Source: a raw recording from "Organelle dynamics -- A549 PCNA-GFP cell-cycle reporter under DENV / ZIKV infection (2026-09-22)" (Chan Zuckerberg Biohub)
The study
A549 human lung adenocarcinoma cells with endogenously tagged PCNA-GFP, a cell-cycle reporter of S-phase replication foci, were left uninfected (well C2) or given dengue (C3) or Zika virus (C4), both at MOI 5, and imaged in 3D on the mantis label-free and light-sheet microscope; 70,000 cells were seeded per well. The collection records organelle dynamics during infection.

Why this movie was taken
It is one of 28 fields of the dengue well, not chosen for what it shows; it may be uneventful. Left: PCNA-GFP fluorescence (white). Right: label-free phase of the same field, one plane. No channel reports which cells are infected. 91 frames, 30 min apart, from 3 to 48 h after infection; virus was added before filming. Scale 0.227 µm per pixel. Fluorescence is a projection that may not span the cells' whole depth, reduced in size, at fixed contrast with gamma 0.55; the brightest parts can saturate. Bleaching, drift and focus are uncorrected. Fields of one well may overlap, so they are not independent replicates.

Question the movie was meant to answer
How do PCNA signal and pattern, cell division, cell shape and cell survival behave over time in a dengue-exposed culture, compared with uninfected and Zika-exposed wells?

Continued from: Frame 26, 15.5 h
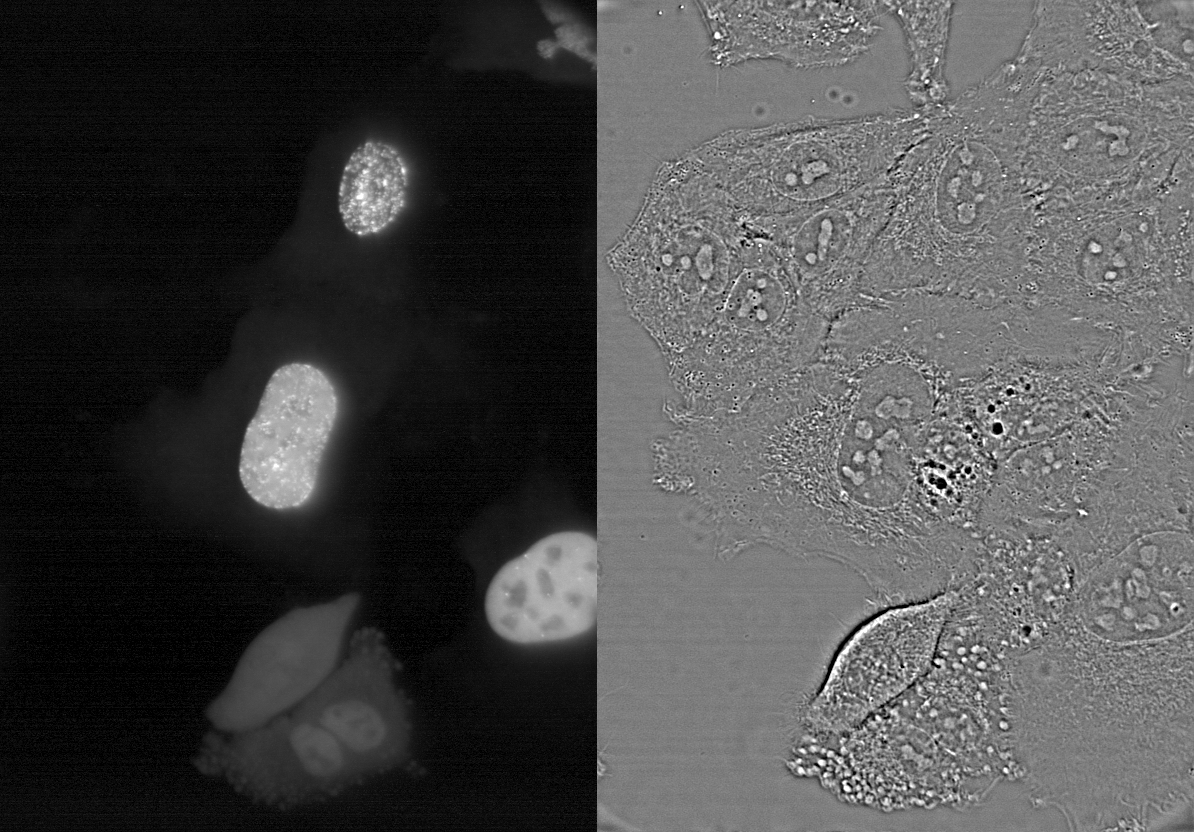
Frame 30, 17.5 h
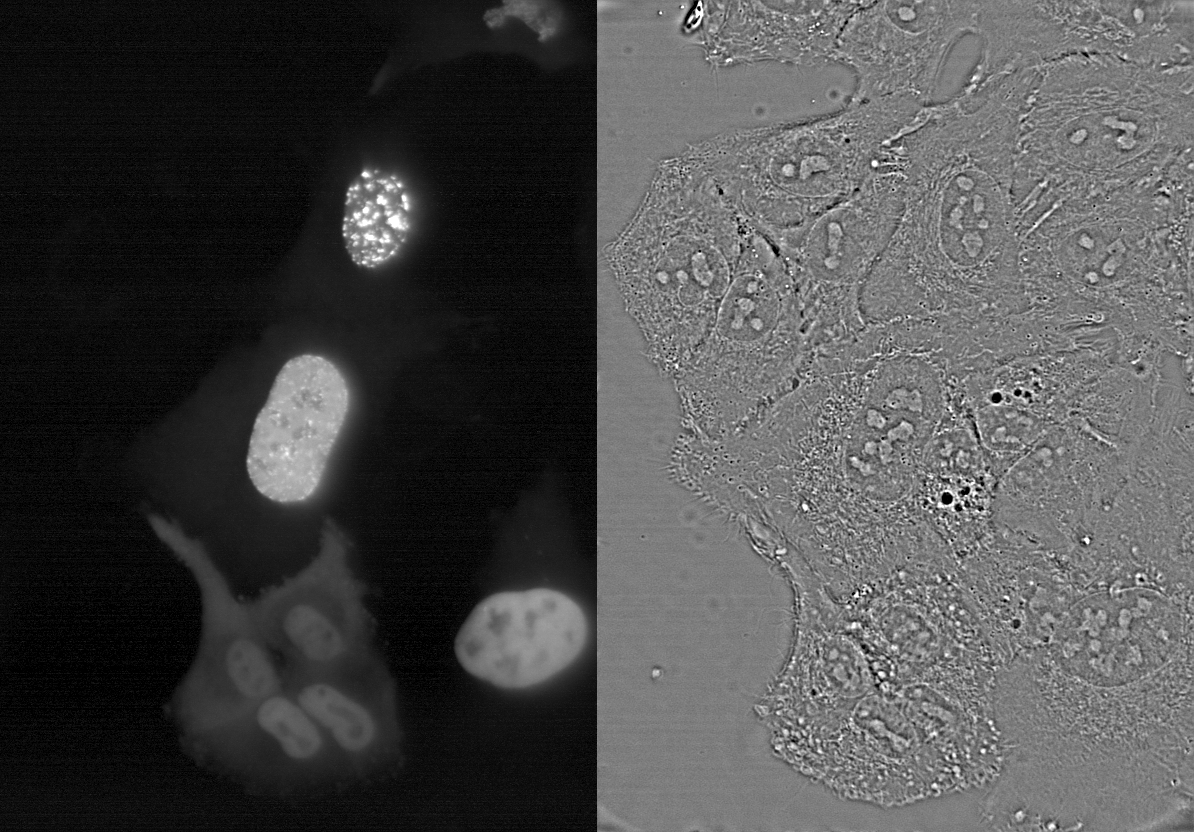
The second cell of the tagged pair completes mitosis. Its spindle-shaped body has split into two rounded, blebbing daughters by 16.0 h; they respread by 16.5 h, and both have distinct nuclei by 17.0 h. PCNA concentrates again in these nuclei as the rebuilt envelopes presumably resume import. Four small, dim nuclei without foci now sit together, as expected in early G1, and one newer daughter sends a long process along the central cell's edge.

The upper nucleus gathers its foci into large bright clumps by 17.5 h, a late-S pattern that resolves its stage. The central nucleus keeps only scattered points over a largely smooth background, so most of its clamp has been released; the residue could be the last replicating DNA or slow unloading. If it was already replicating at 3 h, its S phase took at least about 11 h, which large DNA content or replication stress could explain. The large neighbouring nucleus loses its last foci and remains in G2. Nucleoli beside both vacuole groups, with a boundary between them, strengthen the case for division there. Infection remains unreadable.

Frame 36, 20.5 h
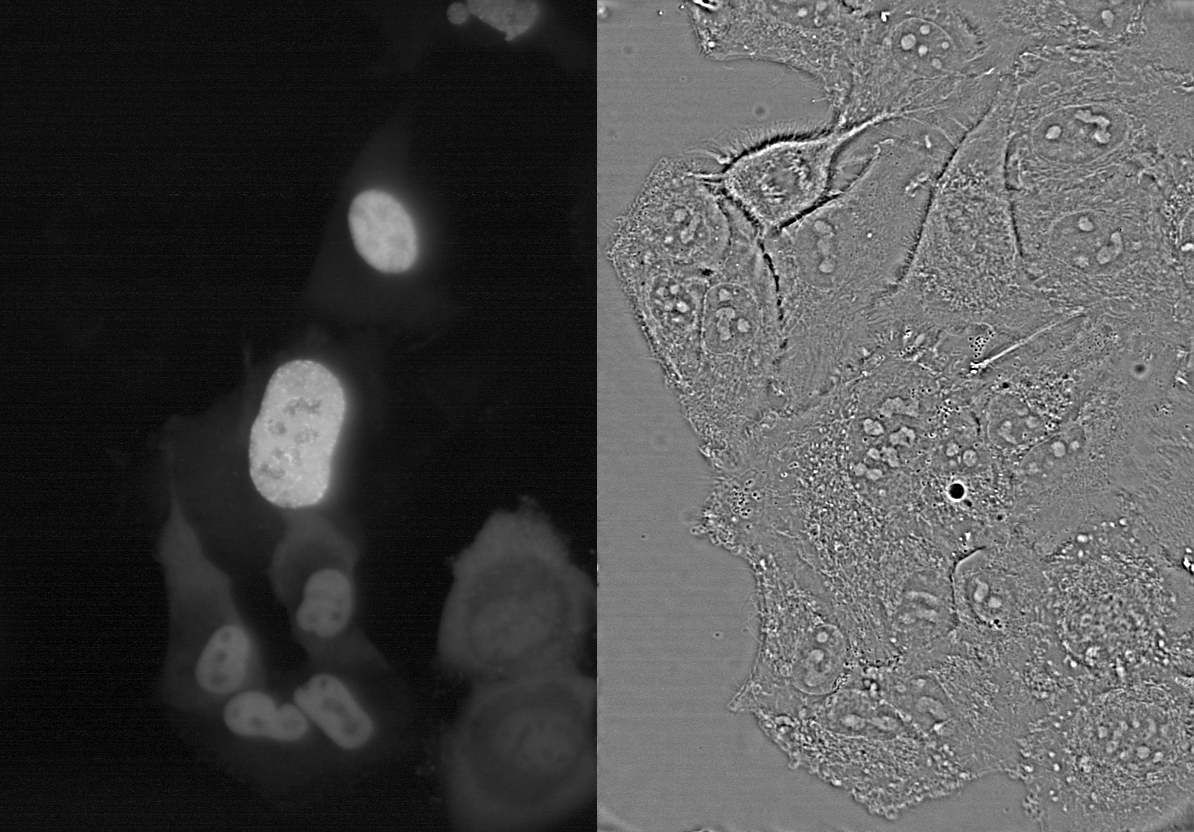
The large tagged cell beside the vacuole-bearing cells leaves G2 and divides. Its nucleus folds by 18.0 h, and by 18.5 h the cell is a sphere held by retraction fibres, with PCNA released cell-wide except at a thin dark metaphase plate. Two blebbing daughters at 19.0 h respread quickly, but PCNA is still not concentrated in their faint nuclei at 20.5 h, so nuclear re-import seems slower than in the earlier daughters. An untagged cell at the island's free edge also rounds at 18.5 h and splits by 19.0 h.

The upper nucleus loses nearly all its late-S clumps between 17.5 and 18.0 h, entering G2. By 20.5 h it is more compact, its nucleoli have faded and the cell has drawn in, suggesting prophase. An untagged neighbour contracts with coarse chromatin, probably also entering mitosis. A large lobed tagged nucleus at the field's margin likewise trades bright foci for nearly even PCNA by 20.5 h.

The four G1 nuclei regain PCNA without foci as their cells spread apart. The central nucleus's last points fade until its texture approaches that of the upper nucleus in G2, so it has probably finished S phase. Repeated divisions argue against a culture-wide cell-cycle arrest, but infection status remains unknown.

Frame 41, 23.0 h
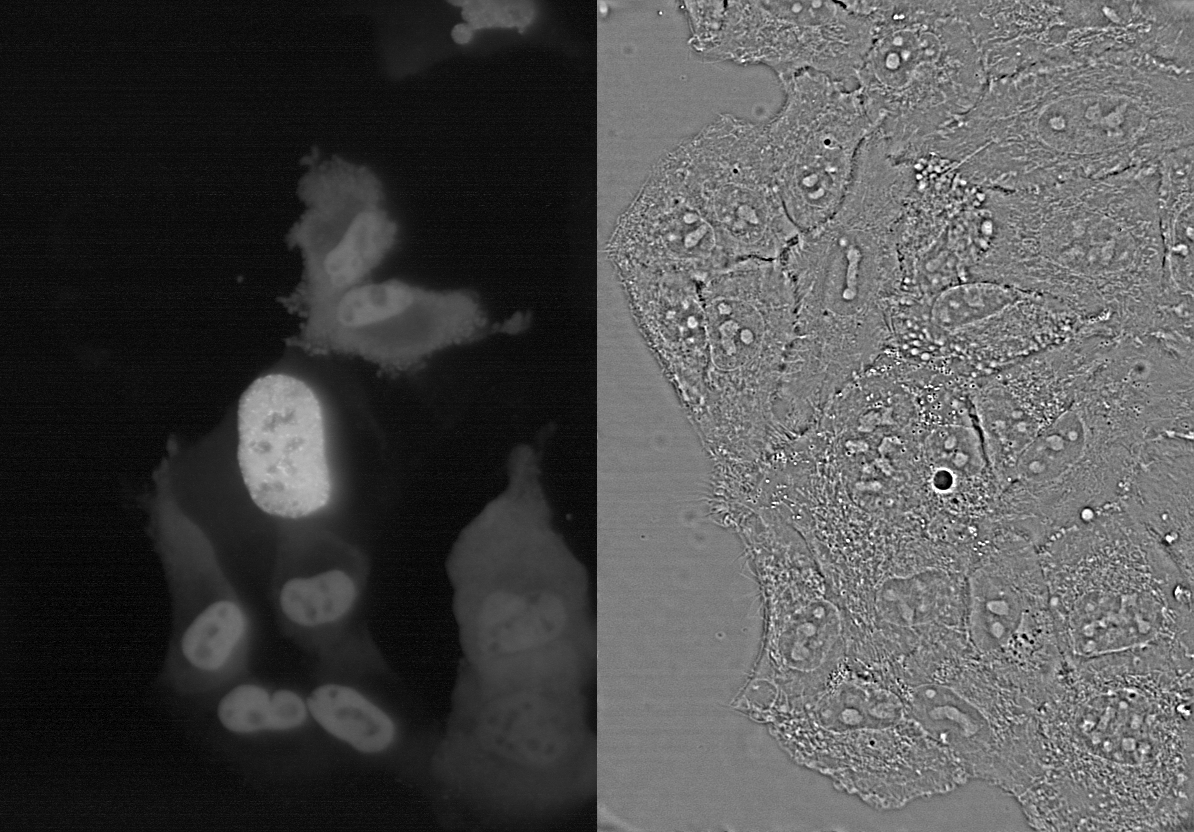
The upper tagged cell completes mitosis, confirming the suspected prophase. By 21.0 h it is a sphere with PCNA spread cell-wide around banded chromosomes, and by 21.5 h it has split into two blebbing daughters. G2 therefore lasted about 3 h. Both daughters rebuild nuclei with nucleoli by 23.0 h, but much PCNA stays in their cytoplasm: the nuclei are only about twice as bright as the cytoplasm, so re-import is incomplete.

The large cell's daughters lag much further. About 4 h after division, one has a modestly PCNA-enriched nucleus and the other almost none. Slow import or a poorly sealed nuclear envelope could explain this; nothing links it to dengue.

The contracted untagged neighbour is already flat at 21.0 h, and its group later holds an extra nucleus. It probably divided, and was likely beyond prophase at 20.5 h, though no split was caught.

The four earlier G1 nuclei still lack foci, so none has visibly entered S phase. The central nucleus is now as even as a G2 nucleus apart from its nucleoli. Unlike the upper and large cells, which divided about 3 h after losing their foci, it shows no sign of mitosis.

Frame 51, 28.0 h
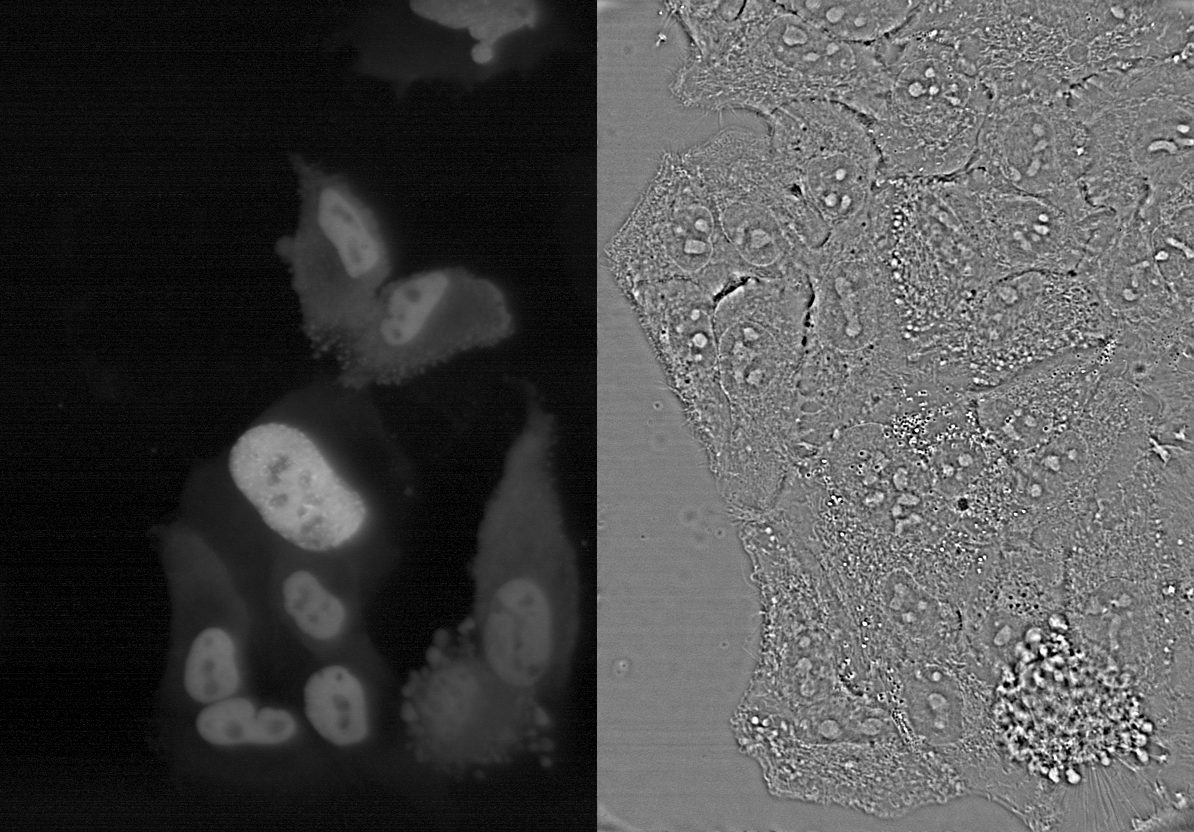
One daughter of the large tagged cell is probably dying by apoptosis, about 9 h after its birth. Its nucleus never visibly concentrated PCNA. The cell draws in at its edges by 27.0 h, and by 28.0 h it has collapsed into a mass of blebs with PCNA-GFP throughout. Actomyosin contraction probably drives this, as in other apoptotic cells. Mitotic exit also causes blebbing, but here there is no preceding plate or division into two. A faulty mitosis or nuclear envelope could have doomed it; dengue is possible but untested. Its sister survives, slowly enriching PCNA in a nucleus crossed by an elongated, PCNA-poor nucleolus.

The upper daughters' nuclei become somewhat clearer against their cytoplasm, though import still looks incomplete. The four older daughters remain without foci, so their G1 now lasts at least 12 h. The central nucleus tilts and stays even, probably held in G2 or a G2-like state.

Near the upper daughters, one untagged cell rounds with retraction fibres at 24.5 h and another contracts into two lobes; both are flat by 25.0 h. By 25.5 h two nuclei separated by a new border lie where the rounded one was, so at least that cell divided.

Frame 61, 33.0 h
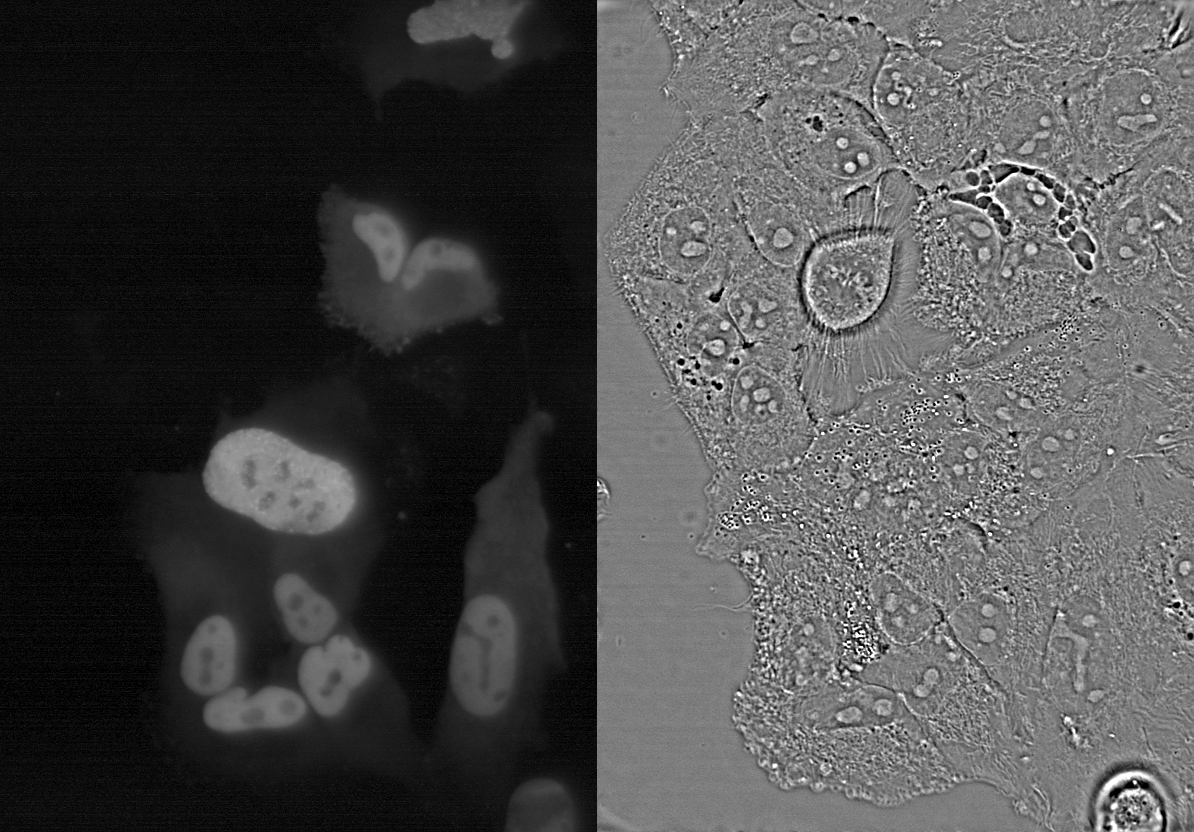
The apoptotic daughter moves from blebbing to a terminal stage. Its blebs draw into a compact mass by 29.0 h, merge into fewer lobes by 30.5 h, and leave a detached-looking sphere by 32.0 h. Bleb contraction has probably run down; PCNA-GFP persists, so this shows no complete membrane rupture. Its sister lives on, its nucleus now about three times as bright as the cytoplasm against about one and a half times at 25 h, so import was delayed rather than blocked.

Untagged neighbours keep cycling: one splits into two rounded daughters at 29.0 h that respread within about half an hour, and another rounds at 33.0 h among radiating retraction fibres, probably in mitosis. A crescent of vacuoles or intercellular gaps opens at an upper tagged daughter's border at 28.5 h and by 30.5 h arches around an untagged neighbour's nucleus; its cause is unknown.

The four older daughters stay focus-free for about 17 h or more, suggesting prolonged G1 or quiescence, while the central nucleus stays even and undivided. None of this identifies infection.

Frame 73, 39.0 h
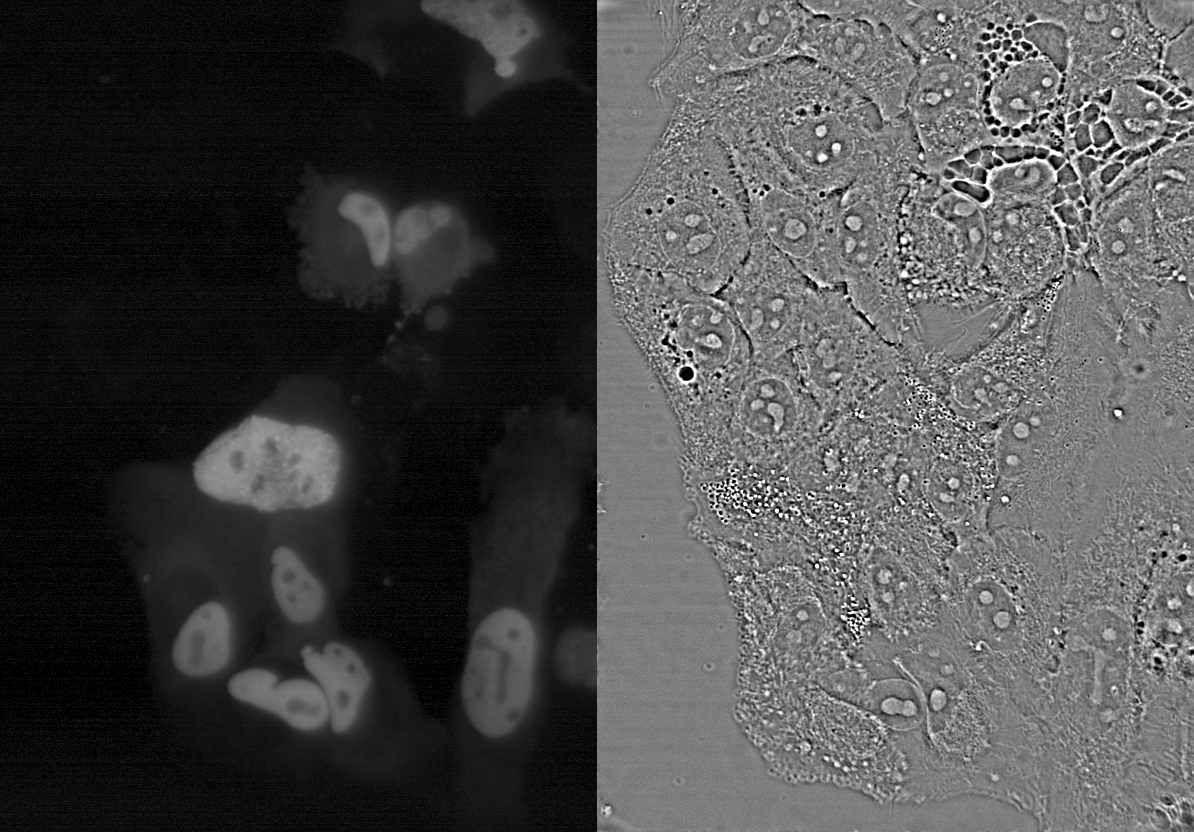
Vacuolation is spreading and is now the culture's main change. The arc beside the upper tagged daughters becomes a honeycomb, and by 39.0 h large vacuoles press around nuclei in at least three adjoining untagged cells; this perinuclear wrapping favours vacuoles over the intercellular gaps I allowed. Smaller vacuoles come and go around two of the four older tagged daughters between 35 and 38 h, so the swelling can reverse. Macropinosomes, endolysosomes or dilated ER are candidates. Zika provokes ER-derived vacuoles in other cells, but vacuoles were here at 3 h and smaller perinuclear clusters also form in an uninfected field, so vacuoles alone do not mark dengue.

Division continues: the cell rounded at 33.0 h is flat by 33.5 h and two extra nuclei later lie there, while another untagged cell splits at 37.0 h. The dead daughter's sphere drifts against its sister, loses its crisp outline by 38.0 h and is slipping out of the field at 39.0 h, still holding PCNA-GFP, so lysis is not shown. The sister spreads a broader front.

The older daughters remain focus-free about 23 h after birth; the central nucleus stays even, with no sign of mitosis.

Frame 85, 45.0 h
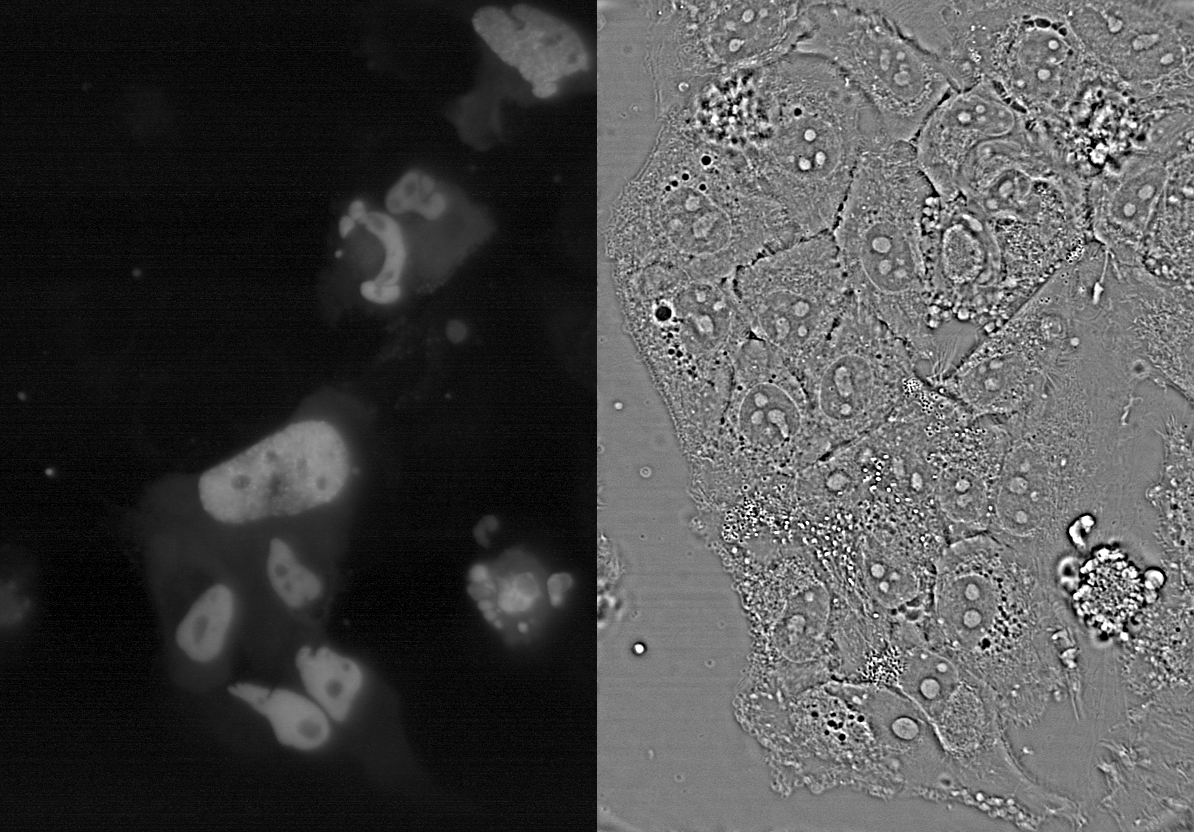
Cell death now becomes the dominant change. The surviving daughter of the large tagged cell keeps a smooth, focus-free nucleus and spread body through 44.0 h, retracts into blebs by 44.5 h and is a compact mass with separated fragments at 45.0 h, PCNA-GFP in blebs and core. With no prophase change or chromosome plate, apoptosis is likelier than mitosis, about 26 h after birth. Both sisters dying suggests inherited damage from their mother's division, though dengue remains possible.

Two untagged cells also die. At 43.0 h one bleb cluster appears within half an hour as a cell pulls in on retraction fibres, leaving bare gaps and losing a nucleus that was intact at 42.5 h, so a resident cell collapsed there. Another cluster replaces a honeycombed region by 45.0 h, so a vacuolated cell probably died. Vacuoles around neighbouring nuclei clear, however, so the swelling is not a one-way path to death.

One upper tagged daughter's nucleus bends into a lobed crescent around a rounded compartment, perhaps a vacuole or engulfed cell. The four older daughters remain focus-free after about 29 h, two with irregular nuclei that extend and retract lobes. The central nucleus stays even and undivided.

